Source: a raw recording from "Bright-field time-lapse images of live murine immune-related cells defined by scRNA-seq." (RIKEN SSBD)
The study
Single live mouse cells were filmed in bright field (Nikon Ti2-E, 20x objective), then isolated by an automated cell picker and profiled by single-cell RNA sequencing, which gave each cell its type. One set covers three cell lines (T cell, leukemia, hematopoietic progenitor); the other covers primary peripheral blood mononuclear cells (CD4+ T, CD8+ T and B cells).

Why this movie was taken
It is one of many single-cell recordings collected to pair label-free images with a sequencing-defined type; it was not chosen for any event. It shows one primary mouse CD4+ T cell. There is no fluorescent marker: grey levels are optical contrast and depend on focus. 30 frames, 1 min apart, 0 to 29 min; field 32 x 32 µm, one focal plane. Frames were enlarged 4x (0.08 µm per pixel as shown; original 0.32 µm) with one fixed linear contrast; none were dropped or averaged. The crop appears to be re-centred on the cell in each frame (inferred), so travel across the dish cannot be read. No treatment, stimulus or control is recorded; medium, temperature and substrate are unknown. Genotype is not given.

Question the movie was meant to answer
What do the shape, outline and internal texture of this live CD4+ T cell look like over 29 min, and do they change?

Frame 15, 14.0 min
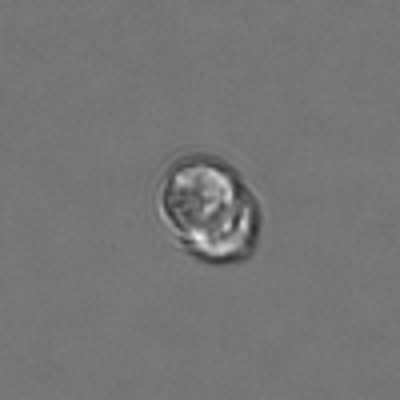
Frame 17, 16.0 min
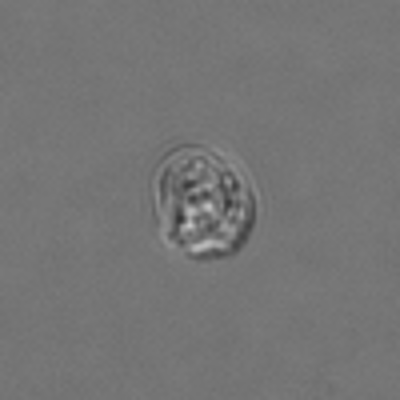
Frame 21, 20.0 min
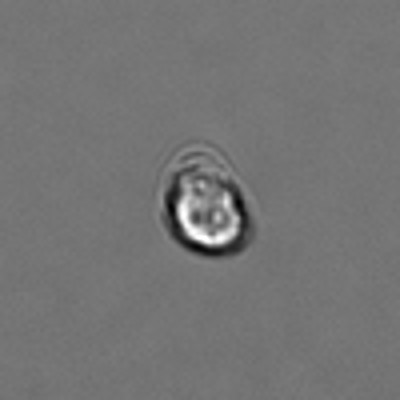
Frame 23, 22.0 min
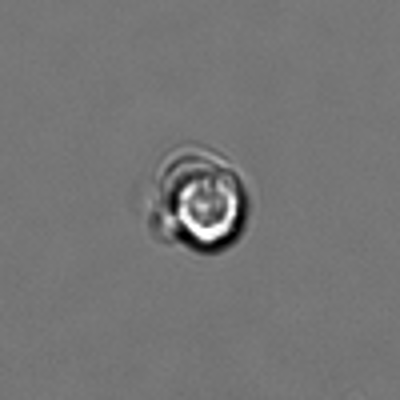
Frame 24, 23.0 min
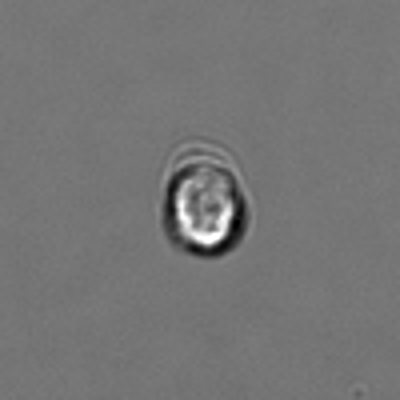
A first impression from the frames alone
The thin lobe changes from leading to trailing through a lobe-free intermediate while the course is kept, and the cell then slows and stops. Frames: a lobe leads at 14 min. At 15-16 min there is no separate lobe and coarse contents fill an oval about 8 by 9 µm. At 17 min the dense body sits eccentrically at the leading side of a pale envelope, and a thin lobe or cap remains on the trailing side through 23 min. By the notes' measurements, speed falls from about 9 to about 3 µm per minute and travel ends at 21-22 min. Inference: a loosely held, drifting cell may have gained a weak anchor through its thin rear sheet, with the body displaced downstream ahead of it. This would be a drift-to-attachment transition, not a change of migratory front. Actively driven nucleus-first movement is an alternative. The order (reversal, slowing, arrest) is not explained by the background.

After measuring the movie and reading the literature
A drifting T cell's thin lobe changes sides
In one movie a mouse helper T cell moving steadily one way shows its thin lobe first ahead and later behind before it comes to rest, but the rear edge slides along as fast as the cell body, so that edge is not a fixed anchor, and four of five comparison cells, including two round B cells, move in a similar direction.

The first reader proposed that this drifting CD4+ T cell gained an anchor through a thin rear sheet and so came to rest. What the claim needs most, a contact image, a flow tracer and a second example, is missing: the full order occurs in 1 of 6 movies. The one decisive test that could be run came out against it.

Although the crop follows the cell, background texture gives its path. That texture is probably fixed to the optics, since two plates share a patch. Stage drift is therefore not fully excluded, but none of five debris spots travelled with a cell and no residual pattern did.

Early on a lobe lies ahead of the body (frames 2, 3, 7, and by eye 15). At frames 16-17 there is no separate lobe. From frame 18 to 23 the body sits toward the leading side and a pale cap trails, by lobe angle in 6 of 6 frames and by outline in 5 of 6. The course stays at 56-59°, and speed falls from 6.2 to 0.8 µm/min by frame 22->23.

Several measurements weaken the story. Lobe-free frames occur earlier. The outline is longer behind at frames 5, 6 and 12 as well, partly from a one-sided halo. The cell almost stopped once before. The quoted 9 µm/min belongs to the first two minutes. Asymmetry and speed show no link, and the cap vanishes while the cell still rests.

The first reader's own refutation test asks whether the rear edge slides with the body. Over 17-20 min rear edge, body and front moved 11.4, 10.3 and 10.6 µm, across thresholds and axes. Usual scatter is 0.7 µm; a held edge would lag by about 10. The same measure does see a front tip run ahead at frame 20.

Four of five comparison cells move in a similar direction, including two round B cells that go 186 and 234 µm. A shared drift is the likeliest reading, but its cause was not measured, the shared sector was noticed afterwards, and one T cell stays still.

My reading: a loosely held cell changes shape while carried, then settles by an unseen contact. A sliding brake or some active crawling remains possible. The nearest work opened describes front-attached and rear-attached T cells under imposed flow, with a free uropod as wind vane. What is left is a single unlabelled example without a mechanism. The record has no paper.

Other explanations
R1. Rear sheet is a fixed anchor (first reader). For: body forward in the envelope at frame 18, cap upstream, rest follows. Against: its own refutation test is met; body-to-rear distance is 6.2 µm at frame 17, 6.8 at 18, 5.7 at 19, 5.5 at 22, so it does not lengthen. About 4%.

R2. A slipping or rolling contact under the upstream lobe or body brakes the cell. For: gradual slowing, leading tail at frame 20, cap upstream at arrest. Against: no contact imaging; cap gone by frame 26 with the cell at rest; no asymmetry-speed link; an earlier near stop came without it. About 15%.

R3. Active crawling with polarity change, or nucleus-first movement. For: vigorous protrusions, variable speed, leading tip at frame 20. Against: same course throughout; round B cells move as fast in the same sector. About 15%.

R4. Stage or dish drift. For: the background pattern is probably fixed to the optics (plate5_3 and plate8_22 share a patch, r 0.79 on 1,550 px; flipped nulls peak at r 0.25; 1 of 15 pairs matched), and stage drift predicts a shared direction. Against: 0 of 5 debris spots travelled with a cell; residual texture moving with the cell is near zero (median r 0.00-0.05 in the five moving cells), though a clean dish would also give zero; plate3_26 is still. Spots could be dust in the optics. About 8%.

R5. Focus or oblique-light fringe makes the cap. For: one-sided halo, focus shift after frame 21, outline longer behind in 24 of 30 frames. Against: at frame 18 the envelope reaches 7.1 µm from the body centre. Likely exaggerates the cap at frames 21-24; as full cause about 3%.

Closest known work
Nearest opened: PMC10651737 (review of upstream migration). Same: T cells under flow may hold an adherent lamellipod upstream with a detached uropod acting as a wind vane; front-attached and rear-attached states both occur. Differs: imposed shear on ICAM-1/VCAM-1 and crawling cells; here substrate and flow are unknown and the upstream edge slides. It cites Valignat 2014 and Hornung 2020, neither opened. What is left as new: one unlabelled example of the lobe changing sides on a constant course, with no mechanism shown.

PMC8058417 (opened). Same: bistable front-attached or rear-attached states; lymphocytes moving near an antifouling surface without adhesion. Differs: activated human T cells, bead assays; passages read do not describe a lobe reversal during drift.

PMC2928276 (opened). Same: T cells that stop lose the uropod and form several lamellipodia. Differs: TCR stimulation, not recorded here.

PMC3212573 (opened). Same: weakly adherent amoeboid cells protrude while gliding or swimming. Differs: not lymphocytes; active propulsion.

PMC6527389 (not opened; abstract): CD4+ T cells move upstream on ICAM-1, downstream on VCAM-1 under flow.

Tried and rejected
Fixed rear anchor: rejected by edge tracking over 12 combinations of threshold and axis and against the scatter in six cells. Lobe-steered travel: rejected by unchanged course. Treating background as dish-fixed: withdrawn after two plates shared a pattern; debris and residual texture used instead. Shape-speed link: none found. Automated lobe angle: unreliable where the lobe is thick or the halo dominates (frame 15). Debris as flow tracers: none moved, so flow was not measured. Searches for spontaneous lobe reversal in T cells found no match.

Processing: 4x bicubic enlargement cannot create 2 µm lobes or tens of µm of travel; no frames were averaged or projected. Re-centring hides travel, which was recovered by registration. One-minute sampling may miss rotation or brief turns between frames, so continuity of one lobe is not shown. A single focal plane cannot tell a lobe that moved around the body from one that passed above or below it.

